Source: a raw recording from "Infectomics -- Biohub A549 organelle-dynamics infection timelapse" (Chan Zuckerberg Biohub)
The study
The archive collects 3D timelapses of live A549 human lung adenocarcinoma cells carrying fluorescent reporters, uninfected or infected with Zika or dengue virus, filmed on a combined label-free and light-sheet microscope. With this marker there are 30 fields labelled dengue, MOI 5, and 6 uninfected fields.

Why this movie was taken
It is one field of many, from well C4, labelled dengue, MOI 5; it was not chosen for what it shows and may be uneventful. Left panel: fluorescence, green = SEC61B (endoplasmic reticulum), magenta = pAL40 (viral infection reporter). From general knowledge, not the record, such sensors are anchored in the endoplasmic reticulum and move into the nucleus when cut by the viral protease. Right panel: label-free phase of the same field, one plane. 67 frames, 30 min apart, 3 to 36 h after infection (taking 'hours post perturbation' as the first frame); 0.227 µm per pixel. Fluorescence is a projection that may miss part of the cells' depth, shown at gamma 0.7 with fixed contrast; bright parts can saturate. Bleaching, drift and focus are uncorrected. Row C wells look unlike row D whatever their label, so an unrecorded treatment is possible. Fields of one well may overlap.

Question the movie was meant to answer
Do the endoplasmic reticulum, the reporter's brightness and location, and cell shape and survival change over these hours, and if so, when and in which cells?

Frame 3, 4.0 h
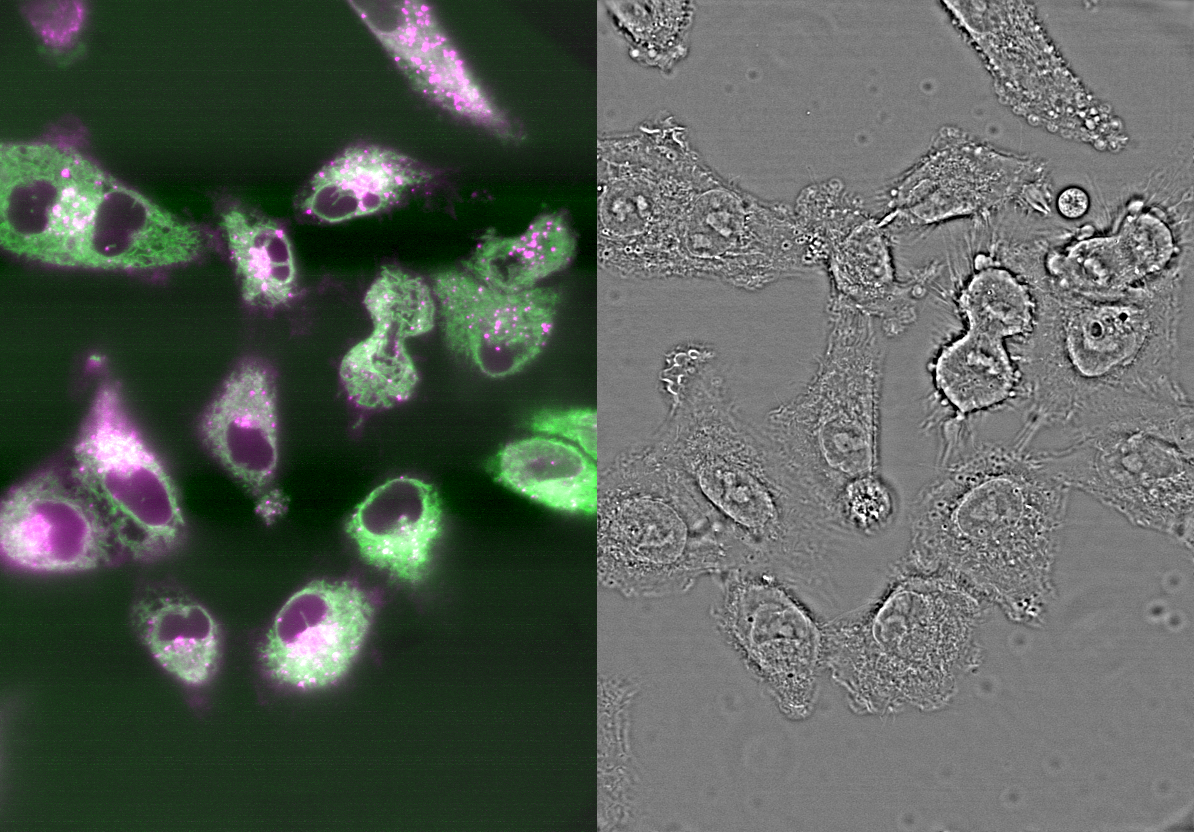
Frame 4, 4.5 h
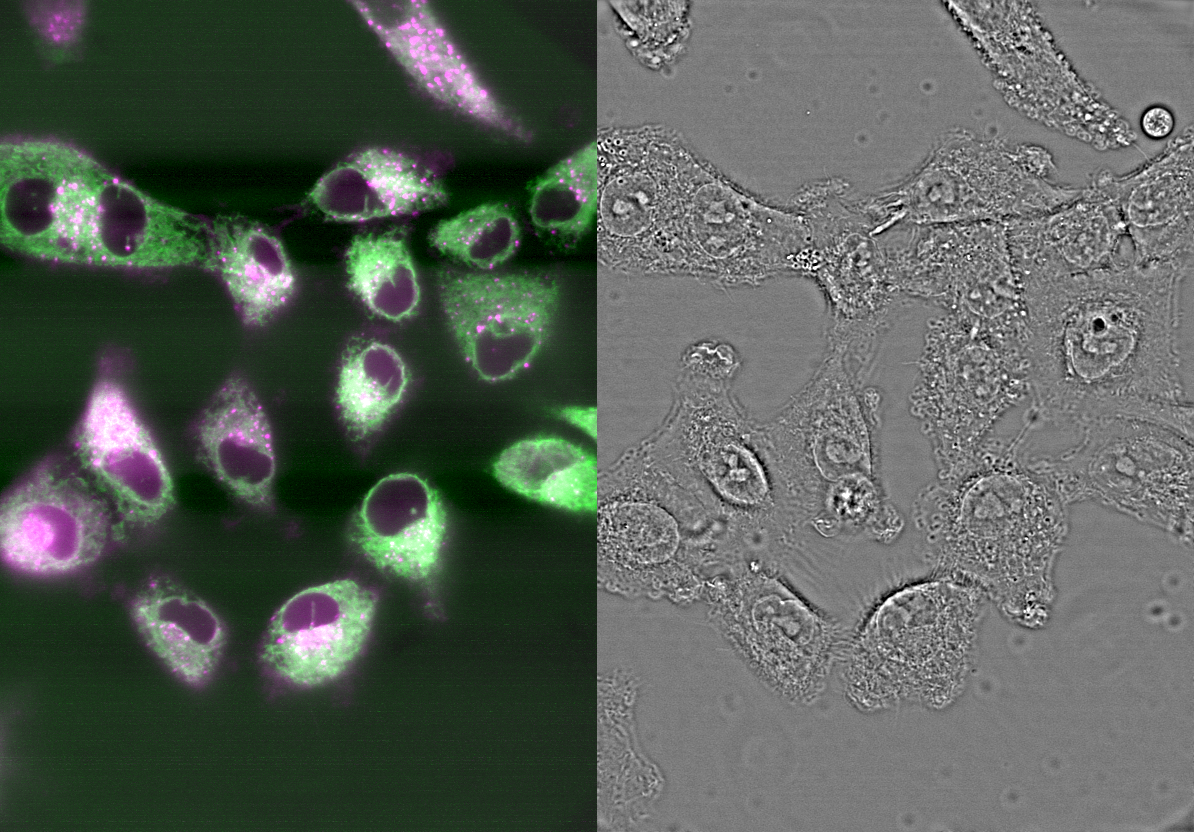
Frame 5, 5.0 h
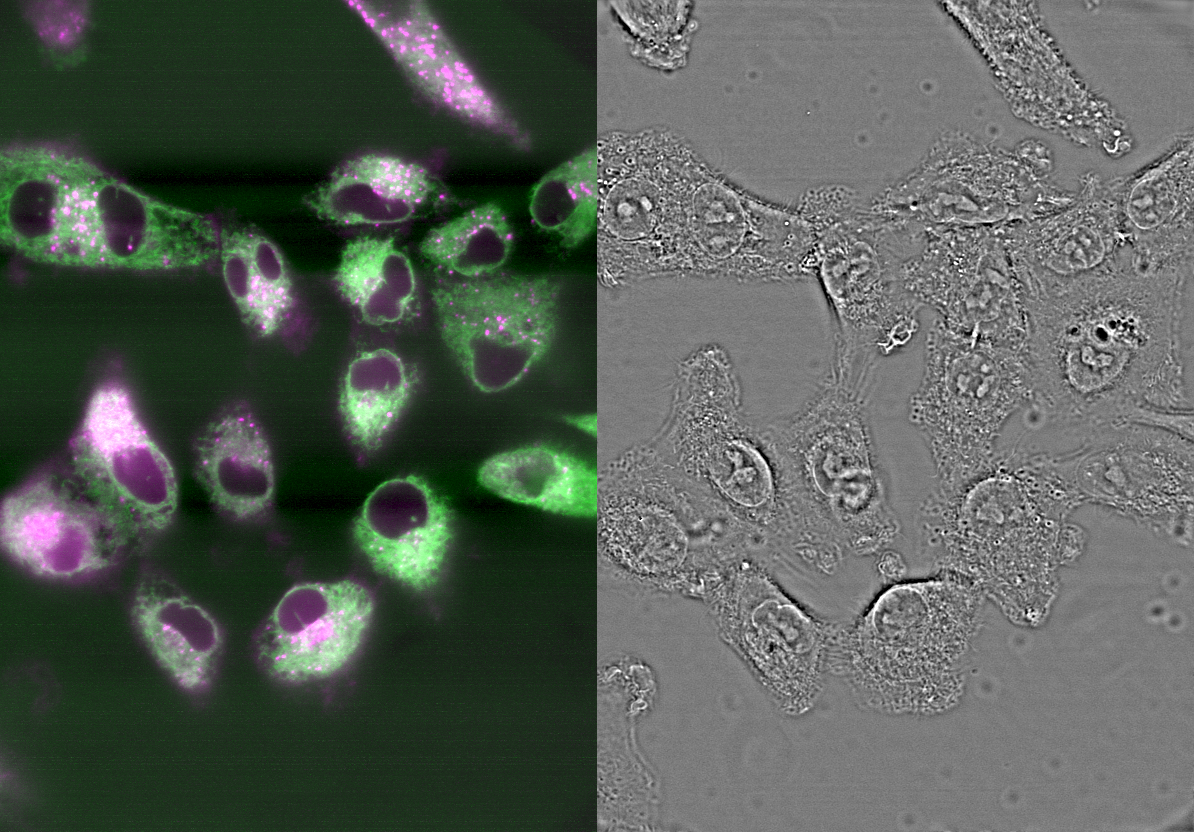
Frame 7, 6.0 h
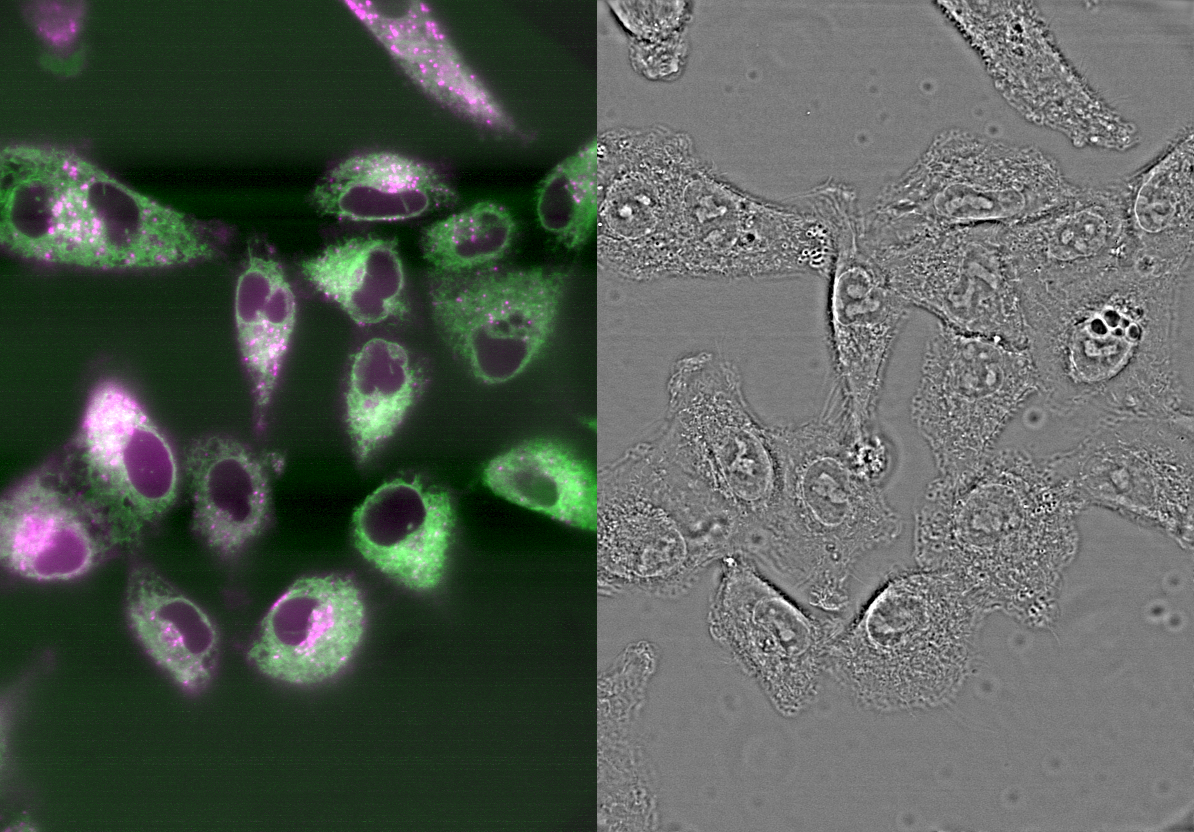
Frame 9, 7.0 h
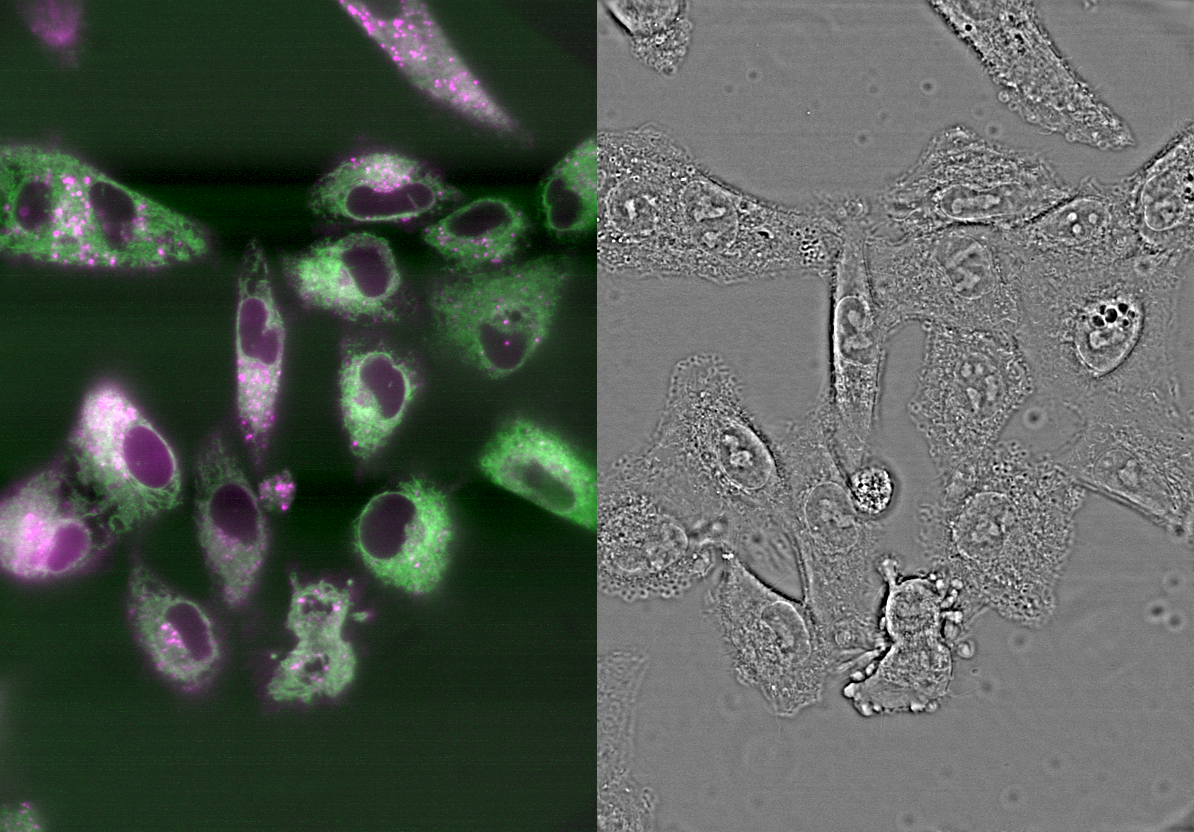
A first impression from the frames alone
Each lineage divides once and no traceable daughter divides again, even those followed for more than 30 h. Seen: every mother that divides inside the field seems to be a cell already present at 3 h (upper central cell, its neighbour, bottom cell, reporter-rich left cell, vacuolated cell, large right cell, migrating cell, lower-left cell). The daughters I can follow do not divide again. These include the spindle cell, the upper elongated cell, the triangular cell and the lowest spread cell; two daughters instead die. Known: A549 usually doubles in roughly a day and has wild-type p53. Inference: the later scarcity of divisions may not be a chance lull. Mothers committed before imaging may complete mitosis while cells born under imaging, light, virus or treatment arrest or cycle very slowly, for example through p53/p21. The notes describe sparse division but not this split by generation.

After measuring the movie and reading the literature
Daughter cells do not divide again here
In this 33-hour movie nine cells divide once and none of their 18 daughters divides again, but ten were watched for 26 hours or less and the seven seen alive past 27 hours come from only four mothers, so this is at most weak evidence of slowed or stopped division, of unknown cause.

Two results go against the broad claim. Uninfected C2 contains a daughter born at frames 7–8 that divides at frames 59–60, 26 h later, followed in every frame. And D2, where at least four daughters clearly divide again after about 20.5, 22, 22 and 27 h, also holds at least two that seem undivided for about 27 and 32 h (less securely tracked). I did not count D2, C2 or D4 daughters fully, so I have no rate to compare with.

Within this C4 field the observation holds. Nine cells divide, 9 of 9 can be followed back to the first frame, and 0 of their 18 daughters divide again. The first reader missed a third pair at 4 h and the time of the 29.5 h division. Two daughters die and several round up. The rounded ones are not seen to divide: they stay small, about 12–14 µm against 18–24 µm for most measured mitotic mothers, and never split (rough fits). The second divisions found in D2 and C2 show that the method can see them, and neither depth projection nor the single phase plane would hide rounding and splitting.

The split by generation is largely a matter of time. A founder is scored if it finishes whatever is left of its cycle; a daughter must complete a whole one. Ten of 18 daughters were followed for 26 h or less. Only seven, from four mothers, were alive past 27 h. Published A549 controls double in 19 h, so 0 of 7 hints at slowing or arrest, but sisters share fates and some daughters arrest even in unperturbed cultures. Founders that never divide, at least three here, also blur the contrast. I put real slowing at about 55%.

The cause is untested. Dengue is not favoured: the C4 reporter does not enter nuclei while D4's does, though that index mixes bleaching with location. C3 repeats the pattern in two short lineages. A local or row C condition, light damage, or both remain open; D2 cells redivide under the same schedule, so light need not stop division. The proposed p53/p21 arrest has no readout, and mothers dividing at 16 to 29.5 h were probably not committed before filming.

The archive has no paper and its record reports no divisions. The nearest known result is drug-treated cells dividing only once; mothers finishing while daughters stop through p21 is also known, as is p21 quiescence in A549. What remains is one small field with a weak hint. Full lineage counts in C2 and row D, a low-light control and p21 staining would decide.

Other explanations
Window and chance with an ordinary, variable cycle: about 45% as the whole story. For: 10 of 18 daughters uninformative, four related pairs, undivided D2 daughters. Against: 0 of 7 past 27 h.
Given real slowing, its cause cannot be told apart:
- Local or row C condition (treatment, sparse plating, medium): plausible; the record names none, and the C2 redivision shows it is not absolute.
- Light damage: plausible; bleaching is visible. D2 cells redivide on the same schedule, so light alone need not stop division, but sensitivity may differ.
- Dengue: unlikely, about 5%; no nuclear reporter signal here.
- Inherited p53/p21 arrest: possible downstream of any stress, no readout. Mothers dividing at 16–29.5 h were probably not committed at 3 h, which counts against that part of the idea.
Missed second divisions: under 5% for in-field cells; the same reading found them in D2 and C2.
Projection or excerpting: fluorescence is a depth projection and phase is one plane, but rounding and splitting are plain in phase and the movie is complete (67 of 67 frames), so they did not create the zero. Field edges and the 33 h window did limit it.

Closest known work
Nearest: PMC2010114 (passages opened): time-lapse pedigrees in which mouse osteosarcoma cells under 4 mM misonidazole divided only once. Same form of result; there with a known drug and controls. What is left as new: only that a field of A549 cells in this archive looks similar, without a known cause.
PMC10359942 (passages opened): glucose withdrawal lets mothers finish while daughters become quiescent through inherited p21, RPE1 cells.
PMC5364389 (passages opened): mother damage and p21 arrest daughters; in unperturbed RPE1, 16% of sister pairs both arrest and in 14% one does. So some arrested daughters are expected without any treatment.
PMC11876327 (passages opened): p21-dependent quiescence in lung cancer cells including A549, also when unperturbed.
PMC6039982 (passages opened): A549 pedigrees, control doubling time 19 h.
PMC12738901, PMC10620154 (search abstracts only): light and mitotic timing.

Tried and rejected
Footprint segmentation for daughter growth: late masks shrink with bleaching and seeds failed. Circle fits: rough; f14 failed and the smallest fits are doubtful. Late rounding as second mitosis: rejected for the in-field daughters, which stay small and never split. Right-edge rounding f51–54: not usable, cell of unknown ancestry. My first reading that row C shares an arrest was narrowed: C2 has a second division, C3 has two short lineages, and D2 has apparently undivided daughters too. A D2 redivision fraction was not computed (crowded field).

